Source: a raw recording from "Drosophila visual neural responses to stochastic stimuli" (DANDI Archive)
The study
The authors alter ion channel expression in single cell types of the fly's motion-detection circuit and ask how the timing of excitatory and inhibitory inputs relates to the speed tuning of motion detection. Tm3 neurons are excitatory medulla inputs to the direction-selective T4 cells, which respond to moving light edges.

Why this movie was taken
It is one of many recordings made to measure the visual responses of individual cell types, with and without manipulation. This living female Drosophila melanogaster carries RNAi against the potassium channel slowpoke in Tm3; control flies without it were recorded separately. The single panel shows two-photon fluorescence (930 nm excitation) of Tm3 axons in the optic lobe with GCaMP6f, brighter when calcium rises. The clip is an excerpt, 0 to 59.69 s, 195 frames of four averaged raw frames each (about 0.31 s per frame, assuming 13 Hz; the series header says 3 Hz, taken to be an error). The session used visual stimuli, but what was shown and when is not stored. Frames appear already motion-corrected, which can leave black margins and jumps; they are lightly smoothed, with fixed contrast. Horizontal stripes or uniform flicker are probably stray stimulus light. Scale is not recorded; the picture may be rotated or mirrored. The clip was not chosen for its content and may be uneventful.

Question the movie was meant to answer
How does calcium in Tm3 axons vary over time during a visual stimulus session in a fly with slowpoke RNAi in Tm3?

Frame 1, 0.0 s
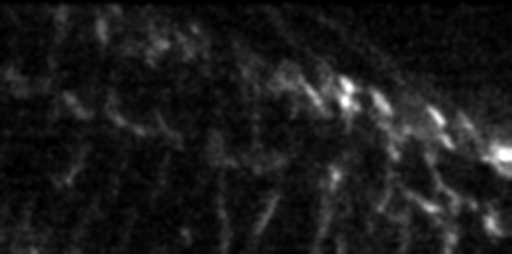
Tm3 neurons carry brightness-increment signals through the fly's medulla, and their axons here form a repeating array, as expected where neighbouring cells serve neighbouring points in visual space. Elongated, bright varicosities line up in an oblique band, probably terminals in one medulla layer, while thinner neurites run away from it and some branch; I cannot assign layers with certainty from this view.

From other work, L1 drives Tm3 by sign inversion: light reduces L1's glutamate release, which relieves inhibition and depolarizes Tm3. Calcium then enters the terminals and promotes acetylcholine release onto T4 dendrites in layer M10. Slowpoke encodes a BK potassium channel, opened by depolarization and calcium together, that normally helps repolarize the membrane. Knocking it down could therefore enlarge or prolong calcium signals, and so shift the timing of T4's excitation, though compensation by other channels is possible. This clip alone, lacking a control, cannot test that.

At this moment GCaMP6f is uneven: a few terminals are bright, especially at one end of the band, while many neurites are faint. That could mean higher calcium in those terminals, but equally more indicator or more axon within the focal plane. Only changes over time can separate these, so a resting or driven state cannot yet be assigned.

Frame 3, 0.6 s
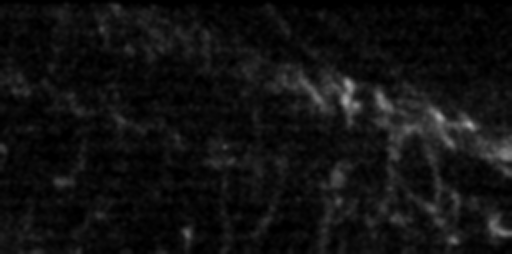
Tm3 axons lose GCaMP6f signal across most of the array within 0.6 s, so calcium may be falling together in many cells after an elevated state that began before the clip. The brightest terminal, at the end of the band, dims most, and much of its loss comes in the first 0.3 s; several neighbouring terminals stay bright at first and fade mainly in the second step. If this is calcium, pumps and buffers are probably clearing it as Tm3 drive weakens. The pace is plausible for GCaMP6f, which itself decays over hundreds of milliseconds, so the dimming cannot time Tm3's voltage or reveal slowed repolarization from slowpoke loss.

Tissue movement is a serious alternative: neurites change outline and branches drop out or reappear, while one terminal near the end of the band brightens as its neighbours fade. A small focal shift could do this, so I treat a shared calcium fall as possible, not established.

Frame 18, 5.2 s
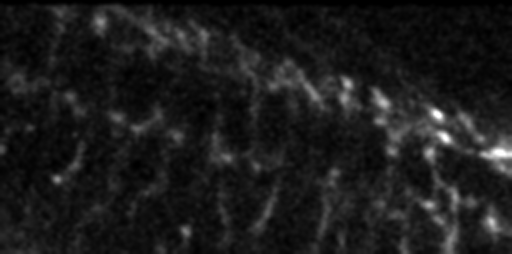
Tm3 axons stay at low GCaMP6f signal for about four seconds, then brighten across the array in a single step between 4.9 and 5.2 s. The rise includes terminals along the whole band, the thin neurites and a second, deeper row of varicosities, perhaps another synaptic layer. If this is calcium, many Tm3 cells were probably depolarized together, as wide-field light changes would do through release from L1 inhibition, with calcium channels opening in the terminals. Such broad recruitment would excite many T4 cells at once.

The timing favours a visual cause. Fine, steady stripes, probably stray stimulus light, cover the field throughout the dim phase and vanish at 4.9 s, one frame before the rise. The display has therefore probably switched to something else, though its content is unknown.

Tissue movement still contributes: near the end of the band, two terminals become intense while the neighbour that stayed brightest through the dim phase changes outline, and neurites sharpen. But the deeper row and the band's dim end brighten in the same step, which a shift of plane alone does not readily explain. The abrupt recovery rules out simple bleaching as the cause of the earlier dimming, but says nothing about slowpoke without a control.

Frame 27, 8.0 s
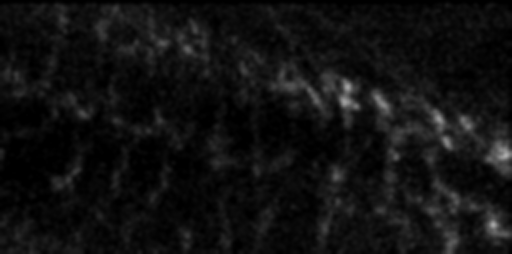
Tm3 axons let calcium sag rather than clear it: the array dims unevenly after 5.2 s, yet at 8.0 s the mid-band cluster and the band's dim end are still well above their level in the dim phase. The stripes that accompanied the dim phase have not returned, so the drive that began near 5 s has probably not ended.

Part of the sag is not focal. The tissue shifts between focal planes, and the curved neurite with a bulb at its tip and the bead below the paired terminals, clear at 5.2 s, return at 7.4 s. In that returning view the paired terminals and the end terminal have only about half to two-thirds of their 5.2 s signal, which favours a real fall in calcium. It is brief, however: by 7.7 s, in nearly the same view, most of these terminals have regained some signal, before the array dims again at 8.0 s.

Such quick reversals fit a Tm3 drive that fluctuates from moment to moment, with pumps clearing calcium between bouts. The end terminal stays intense until about 6.8 s, but one terminal at the field's edge cannot show that its cell clears calcium more slowly, and no slowpoke effect can be read from it.

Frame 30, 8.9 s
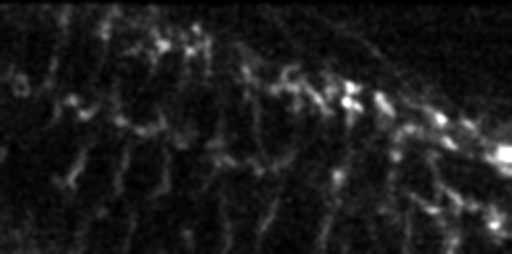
Tm3 axons regain calcium across the array within about 0.9 s, probably because drive strengthens again after the sag. The end terminal, its paired neighbours and the deeper varicosities make about half or more of their gain by 8.3 s, whereas the cluster midway along the band gains mostly in the last 0.3 s; the end terminal is the most intense by 8.9 s. Staggered drive, as from a light pattern reaching different points of visual space in turn, could produce this order, but so could tissue tilting back into focus.

Focus clearly contributes: thin neurites and branches sharpen, and a faint fibre beyond the band appears. Yet several mid-band terminals keep much the same position and outline while growing much brighter, which favours added calcium there. The sag and recovery suggest that Tm3 cells can be driven again within about a second, without first clearing to their quiet level, but they do not reveal the stimulus or any slowpoke effect.

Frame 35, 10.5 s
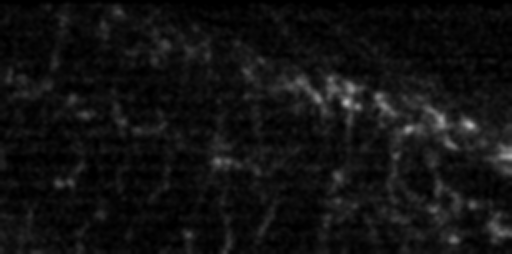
Tm3 axons lose calcium across the whole array, probably because drive is withdrawn and pumps clear the terminals. Most of the fall takes about a second, from 9.5 to 10.5 s, and it reaches the end terminal, the mid-band cluster, the band's dim end and the deeper varicosities together. Terminals at the dim end do flicker lower at 9.2 s, but they regain most of that loss by 9.5 s, so they do not lead the decline.

The steady stripes seen in the earlier dim phase return between about 9.8 and 10.2 s, as the fall develops. If they are stray stimulus light, the display has probably switched back, and Tm3's drive with it.

The tissue shifts focus at 9.5 to 9.8 s, blurring the arched neurite and its bead. By 10.2 s these axons regain much the same outline as at 8.9 s, yet most neighbouring terminals are dimmer, and dimmer still by 10.5 s, which favours calcium loss over focus alone. One small terminal beside the end terminal keeps most of its signal, perhaps because its Tm3 cell still receives drive, or because it simply holds more indicator.

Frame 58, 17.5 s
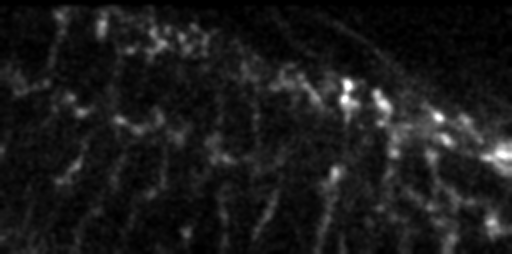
Tm3 axons stay in a low-calcium state for about four seconds, then take up calcium together for a second broad rise. Most terminals are already faint by about 11 s and remain so at 14.2 s, as expected if drive is weak and pumps hold calcium near baseline. At 15.1 s the terminals toward the bright end, the band's dim end and the deeper varicosities have all begun to recover, and by 15.7 s the mid-band cluster has joined. After a brief dimming near 16.6 s, the whole array is brighter still at 17.5 s.

The stripes fade at about 15 s, just as recovery begins, and an irregular flicker of the background replaces them. If both are stray stimulus light, the display has probably left a steady state for a changing one, as it seemed to do near 5 s, and that change drives Tm3.

Focus again alternates, and the dimming at 16.6 s coincides with a darker background, so details of the order are uncertain. But the same axon profiles appear at 15.1 and 17.5 s and are clearly brighter the second time, which favours added calcium. The small terminal beside the end terminal stays visible through the quiet phase and barely brightens with its neighbours, so its earlier persistence probably reflected indicator content or focus rather than continued drive.

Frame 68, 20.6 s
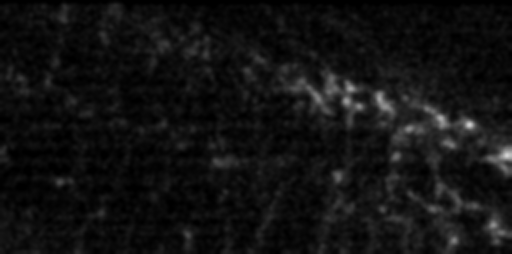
Tm3 axons probably hold raised calcium for another two seconds or more, then lose it together within about 0.9 s. The bright phase is uneven: matching axon profiles are dimmer at 19.1 than at 18.2 s, but those at 19.7 s are brighter than at 17.5 s, including the neighbouring terminals and a bulbous neurite near the band's bright end. Continued or renewed drive could explain this; one long light response need not.

The fall begins by 20.0 s and is strong by 20.6 s, when the deeper varicosities and the dimmer end of the band are almost lost. The axons near the bright end resemble their profiles at 18.5 s and keep crisp outlines, yet are much dimmer, so calcium clearance explains this better than defocus. The end terminal now fades along with its neighbours, further weakening the idea that it clears calcium more slowly. Without stimulus timing, the longer activity cannot be attributed to slowpoke loss.

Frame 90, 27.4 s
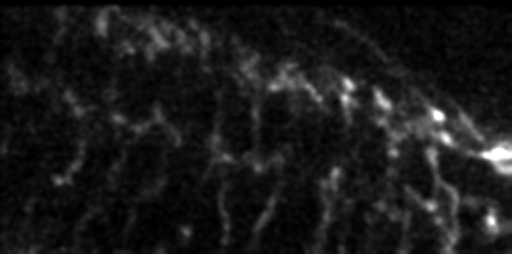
Tm3 axons finish clearing calcium, rest near their lowest signal for a few seconds, then take it up together for a third broad rise. The array fades further to 22.8 s and stays faint at 24.0 s. Recovery is slight by 25.2 s and steep by 25.5 s, when terminals near the bright end, the mid-band cluster, the deeper varicosities and their thin neurites all brighten in one step. After a modest sag to 27.1 s, the array is bright again at 27.4 s, with the largest new gain in the paired terminals near the bright end and along the band's dim end.

The tissue again alternates between focal planes, so the late gain may be partly focal. But the branched neurite and end terminal keep similar outlines from 25.2 to 26.2 s while brightening strongly, which favours added calcium.

The stripes again fade at about 25 s, just before the rise. Broad rises have now begun near 5, 15 and 25 s, and broad falls near 10 and 20 s, so a regular cycle of about 10 s, half quiet and half active, is emerging. A repeating visual stimulus would pace Tm3 this way; a fluctuating internal state is less likely to keep such time with stray display light.

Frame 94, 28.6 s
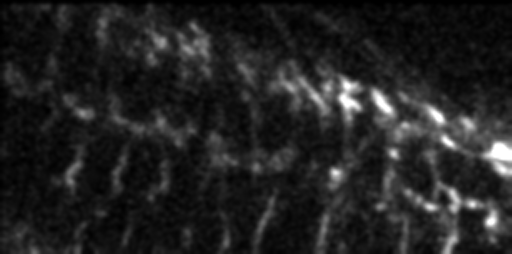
Tm3 axons probably keep calcium raised through this interval, with a brief sag and a regain near the bright end, rather than clearing it as after earlier peaks. The array dims modestly to 28.0 s, while the bulbous neurite near the end terminal fades and short neurites below the deeper varicosities appear. This exchange of axons points to another focal shift, so the sag cannot be read as reduced drive.

The step from 28.3 to 28.6 s is more informative: axon profiles stay nearly matched, yet the mid-band cluster, its elongated neighbours and the beads along a lower branch brighten. Calcium entry through renewed or continuing drive explains this best, though a small residual focus change could contribute. The band's dim end changes much less, so the added drive may be local.

In this plane the branch seems to run through beads to the small lower terminal, so these may be boutons of one Tm3 arbor, although overlapping axons could look joined.

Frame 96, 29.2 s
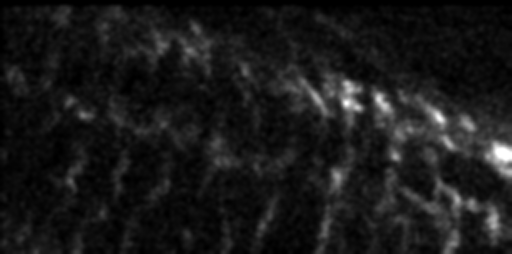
Tm3 axons probably let calcium sag within the high phase here rather than ending it. The deeper varicosities and the lower branch are weaker by 28.9 s, whereas the elongated mid-band terminals stay intense until then and dim clearly only by 29.2 s. Even so, the mid-band cluster still holds several times its quiet-phase signal, and the band's dim end more than twice. The stripes that accompanied the broad falls near 10 and 20 s are absent, so a switch of the stimulus is unlikely. A momentary weakening of drive, with pumps clearing some of the calcium, would suffice.

Those mid-band profiles keep nearly the same position and general shape, which favours some calcium loss, although their softened edges allow some defocus. The end terminal still saturates at its core, so the size of its fall cannot be judged.

The lower branch is harder to read. Its distinct beads give way within 0.3 s to a smooth, fainter neurite, and the thin fibre reaching the end terminal nearly vanishes, so the tissue probably moved in depth. This weakens my reading at 28.6 s: the beads' brief brightening there may have been largely focal, and calling them boutons is less secure.

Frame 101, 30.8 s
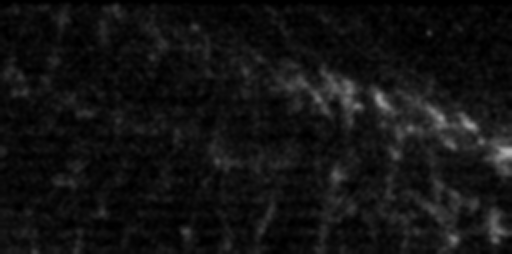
Tm3 axons probably keep calcium high for about another second, then lose it across the array after 30.2 s. Mid-band terminals and those near the bright end are intense again at 30.2 s, though a focal shift from 29.8 s, which exposes other neurites, may contribute; the band's dim end is already weakening by then.

The decline is steep by 30.5 s and deeper by 30.8 s, when the end terminal has dropped out of saturation and the deeper varicosities nearly vanish. Axon profiles at 30.5 s resemble those at 29.2 s but are mostly dimmer, favouring calcium clearance over defocus. A fall this fast is close to GCaMP6f's own decay, so it suggests an abrupt loss of drive but cannot reveal slower repolarization. The small terminal beside the end terminal changes least.

The stripes reappear at 30.2 s, one frame before the steep loss and about 10 s after their last return. They are probably stray stimulus light, and their coming with each broad fall suggests that Tm3 loses its drive whenever the display switches to this state, although its content is unknown.

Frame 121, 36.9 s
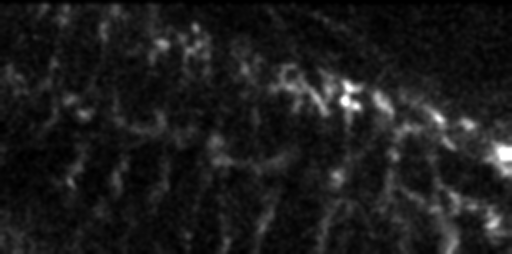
Tm3 axons finish clearing calcium by about 31.4 s, stay near their lowest signal for about three and a half seconds, then take it up together again. The stripes end at about 35.1 s, and the first recovery appears in that frame: the end terminal, the lower of the paired terminals, the band's dim end and the deeper varicosities all gain. Progress is then uneven, with dips at 35.7 and 36.6 s as the tissue moves in depth, before a steep rise at 36.9 s, when the end terminal saturates and a tight mid-band cluster, the deeper varicosities and the lower branch all stand out.

Focus contributes, since fine neurites sharpen, but several elongated terminals brighten with much the same outline from 36.0 to 36.9 s. The small terminal beside the end terminal persists through the trough and barely rises with its neighbours, again suggesting indicator content or focus rather than drive.

The broad falls (near 0.3, 10, 20 and 30 s) and rises (near 5, 15, 25.5 and 35 to 37 s) now recur about every 10 s, each with a change in the probable stray stimulus light. Alternating visual drive therefore probably paces Tm3, although the stimulus itself remains unknown.

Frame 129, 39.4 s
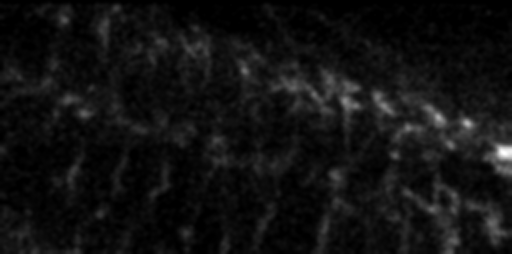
Tm3 axons largely hold calcium raised through this high phase, then lose some of it abruptly at 39.4 s. The tissue moves through another focal plane from 37.5 to 38.5 s, so changes there are uninformative, but by 39.1 s the same profiles return: the tight mid-band cluster, its elongated neighbour and the arched neurite with its bead. The cluster and its neighbour are roughly 15% dimmer than at 37.2 s and the arch little changed, while the end terminal is if anything brighter. That is too mixed to show adaptation or channel inactivation, and drive has probably been well sustained.

By 39.4 s these terminals, the arch and many deeper varicosities all dim within 0.3 s, while largely keeping their outlines, which favours calcium clearance as drive weakens. The diffuse background also darkens, but by far too little to explain the loss. The end terminal's saturated core shrinks, and the small terminal beside it changes less.

A fall now fits the roughly 10 s cycle, but the stripes that came with earlier broad falls are not yet visible and earlier sags recovered, so this one needs to deepen before I call the phase over.

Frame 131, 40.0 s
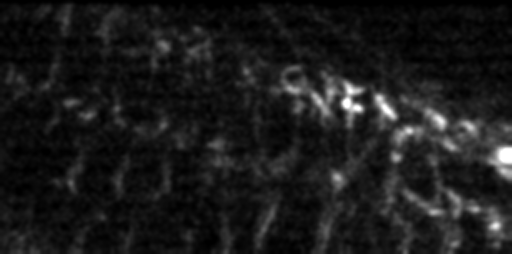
Tm3 axons near the bright end probably take up calcium again rather than finishing their high phase, so the dip at 39.4 s was a brief sag. Most of the gain comes after 39.7 s, when the mid-band cluster, its elongated neighbour and the arched neurite with its bead brighten sharply, and the end terminal's saturated core widens. The band's dim end and its deeper varicosities hardly gain, so any added drive reaches only some Tm3 cells.

Focus contributes: the arch blurs at 39.7 s, then sharpens, and a ring-like profile appears in the band. Yet the cluster and its neighbour keep nearly their 39.4 s shapes while growing much brighter, which favours added calcium.

Faint stripes recur here, about 10 s after those at 30.2 s, when a similar late surge preceded the fall. If they are stray stimulus light, the display may be changing again, perhaps briefly exciting Tm3; the weakly changed background cannot itself account for the brighter terminals.

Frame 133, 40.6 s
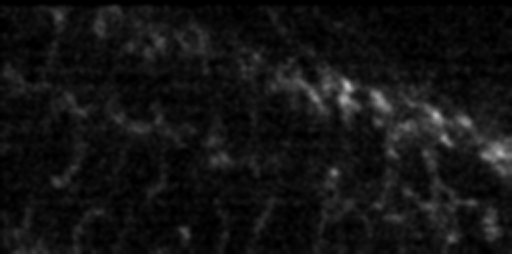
Tm3 axons now probably lose calcium across the brighter part of the array, ending the high phase. The fall begins modestly by 40.3 s and is steep by 40.6 s, when the end terminal drops out of saturation, the mid-band cluster and its elongated neighbour dim strongly, and the beads along the lower branch nearly fade out. A speed close to GCaMP6f's own decay again suggests that drive was withdrawn abruptly, with pumps then clearing the terminals.

Focus shifts as well: the ring-like profile dissolves by 40.3 s, while curved neurites emerge toward the band's dim end. Yet the elongated terminals keep recognizable outlines as they dim, and the loss spans both the band and deeper branches, which favours calcium clearance for much of it. One short terminal just below the band keeps more of its signal, perhaps because it sits better in focus.

The fall comes about 10 s after the one near 30.5 s, also just after a brief surge, which strengthens the case for paced visual drive. It still needs to persist to count as a full trough.

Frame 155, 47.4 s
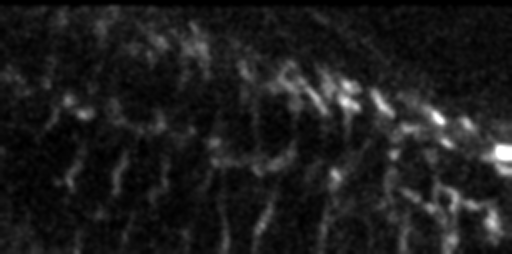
Tm3 axons finish clearing calcium by 41.8 s, stay low for about three seconds, then take it up together again, so the fall at 40.6 s did end the high phase. The stripes vanish at about 44.9 s, and recovery is slight at 45.2 s and clear at 45.5 s, in the end terminal, paired terminals, mid-band cluster and dim end alike. It then builds unevenly: by 47.4 s the end terminal saturates and the cluster, deeper varicosities and lower branch stand out. The rise comes about 10 s after the previous one, which strengthens the case for paced visual drive through L1, though the stimulus remains unknown.

Focus sharpens fine neurites, especially below the dim end. Yet the lower branch's loop and the elongated terminals keep similar outlines at 45.2 and 47.4 s while brightening strongly, which favours added calcium.

The end terminal and the small lower terminal brighten for a single frame at 44.0 s and have dimmed by 44.3 s, more likely from movement at the field's edge than early drive. The small terminal beside the end terminal again persists through the trough and changes little. The two-second climb could reflect building or staggered drive, but cannot be assigned to slowpoke loss.

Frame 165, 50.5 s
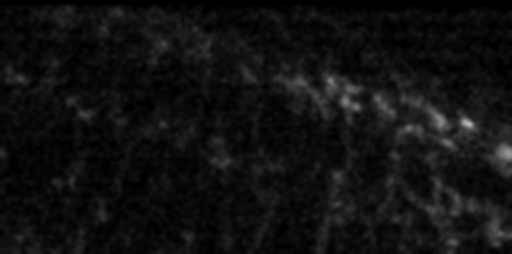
Tm3 axons let calcium build for about two and a half more seconds, then lose it together between 49.8 and 50.5 s. A slight dip at 47.7 s recovers by 48.0 s; neurite outlines change with it, so it is probably partly focal. By 49.8 s the mid-band cluster, elongated terminals, arched neurite and lower branch are roughly a third or more brighter than at 47.4 s, so calcium has not run down and drive has probably been maintained or strengthened.

The stripes return at about 50.2 s as the fall begins. At 50.5 s the end terminal has left saturation and the deeper varicosities nearly vanish. The arch, lower loop and elongated terminals remain recognizable though much dimmer, which favours calcium clearance over defocus. The small terminal beside the end terminal again loses least.

This fall follows the last by about 10 s, supporting paced drive with roughly five-second active halves. In other work Tm3 responds transiently to a five-second light flash [PMC6845231], so flickering or moving patterns that re-excite it repeatedly may sustain this activity, and the irregular flicker of the background in this phase fits that idea. Prolonged responses without slowpoke are another possibility, untestable here.

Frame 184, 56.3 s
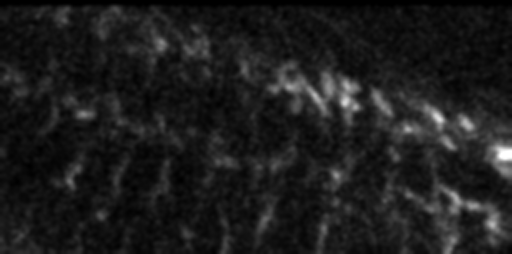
Tm3 axons finish clearing calcium, stay near their lowest signal until about 54.5 s, then probably take it up together for a sixth time. Recovery is clear by 55.4 s and steep by 56.3 s, when the end terminal saturates again and the mid-band cluster, lower branch and deeper varicosities stand out. This rise follows the last by about 10 s, as expected if a repeating visual stimulus relieves L1 inhibition of many Tm3 cells. The strong recovery shows that calcium entry has not obviously run down.

Fine neurites sharpen, so focus contributes, but the elongated terminals near the bright end keep similar outlines from 55.4 to 56.3 s while brightening strongly, which favours added calcium.

The small terminal beside the end terminal stays bright through most of the trough, then blurs and dims at 54.5 s before returning without exceeding its earlier level. That fits a focus-sensitive, indicator-rich profile with little visible response, though it could belong to an undriven cell.

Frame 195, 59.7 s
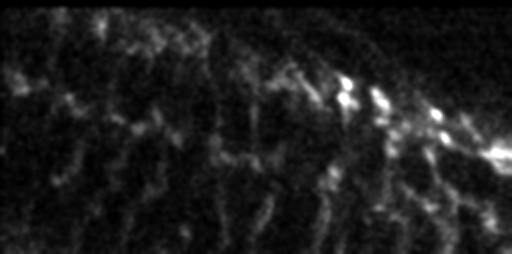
Tm3 axons probably keep calcium raised through most of this high phase, with a partial sag toward the band's dim end, then take up more in the last second. The deeper varicosities there are weak at 57.5 and 57.8 s. The softer array at 58.5 s is mostly defocus, but the arched neurite, lower loop and elongated terminals return at 59.1 s with nearly their 57.8 s outlines and are mostly brighter, as is the dim end, which favours added calcium.

By 59.7 s the paired mid-band terminals and their elongated neighbours become intense. Here the lower loop loses definition and other beads appear, so a focal shift contributes to that final gain. The small terminal beside the end terminal again does not brighten with them.

Similar late surges came near 19.7, 30.2, 40.0 and perhaps 49.8 s, each just before a broad fall, so a repeating stimulus may re-excite Tm3 late in each cycle. The clip ends before the next fall could be seen, and without a control the sustained activity cannot be assigned to slowpoke loss.

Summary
Tm3 neurons carry brightness-increment signals to T4. From other work, light relieves L1's inhibition of Tm3 (glutamate and GABA both contribute to this inversion [PMC6845231]), calcium enters the terminals and acetylcholine is released. Here Tm3 axons alternated between high and low calcium in a cycle of about 10 s, split into roughly equal halves. GCaMP6f fell across the array near 0.3, 10, 20, 30.5, 40.5 and 50.5 s, stayed low for about four seconds, and rose again near 5, 15, 25.5, 35 to 37, 45.5 and 56 s. Terminals in the band, deeper varicosities and thin neurites took part together; most terminals about doubled or nearly tripled their signal. Calcium sagged and recovered within high phases, notably at 8.0 to 8.9 and 39.4 to 40.0 s, and tended to be higher late in each phase than at its start. The axons were active at 59.7 s, much as at 0.0 s.

The stray light kept the same time. Steady stripes filled each quiet half and vanished just before or as calcium rose; they returned at about 10, 20, 30.2, 40.0 and 50.2 s, as calcium began to fall. In the active halves the background flickered irregularly around a similar mean. A steady display alternating with a changing one, each for about five seconds, is therefore the likeliest cause. Tissue repeatedly changed focal plane, so small or single-axon changes are insecure.

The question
The movie answers much of it. Tm3 calcium rises and falls together in many axons, locked to a change in probable stimulus light, with five-second active and quiet halves. The clearest evidence is the rises at 4.9 to 5.2, 25.2 to 25.5 and 45.2 to 47.4 s, and the falls at 30.2 to 30.8, 40.3 to 40.6 and 49.8 to 50.5 s. Peak response did not obviously run down over six cycles. Exact amplitudes and cell-to-cell order remain uncertain because focus shifts and the end terminal saturates, and the period depends on the assumed frame rate. What the display showed is unknown. One control clip without slowpoke RNAi has the same 10 s stripes, with Tm3 calcium also sustained and climbing through stripe-free halves and falling within about one to two seconds of the stripes' return; two other knockdown clips are similar. Sustained activity therefore does not require slowpoke loss, and single clips cannot show whether the knockdown changes its size or timing.

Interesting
1. Tm3 calcium was high when the background light fluctuated and low when it was steady, although the mean background was similar. Tm3 may be answering change rather than mean brightness. Fairly sure of the association; less of the cause, since stray light is only a proxy for what the eye saw. Test: log the display with each frame, and compare steady and flickering light of equal mean.

2. Calcium began to rise within about a second of the stripes ending and was higher in the last second of every active half than in the first, but fell mostly within one second of the stripes' return. Repeated excitation may summate or recruit terminals in turn, then stop abruptly. A similar climb in a control clip makes slowpoke loss an unnecessary explanation. Moderately sure of the asymmetry. Test: identical stimuli in several control and knockdown flies, with voltage imaging.

3. The small terminal beside the end terminal persisted through troughs and barely rose (about 10 to 15%) while its neighbour doubled. It may view an undriven point in space, respond differently, or simply hold more indicator. Low confidence. Test: map its receptive field, with a calcium-insensitive second fluorophore to correct for movement.

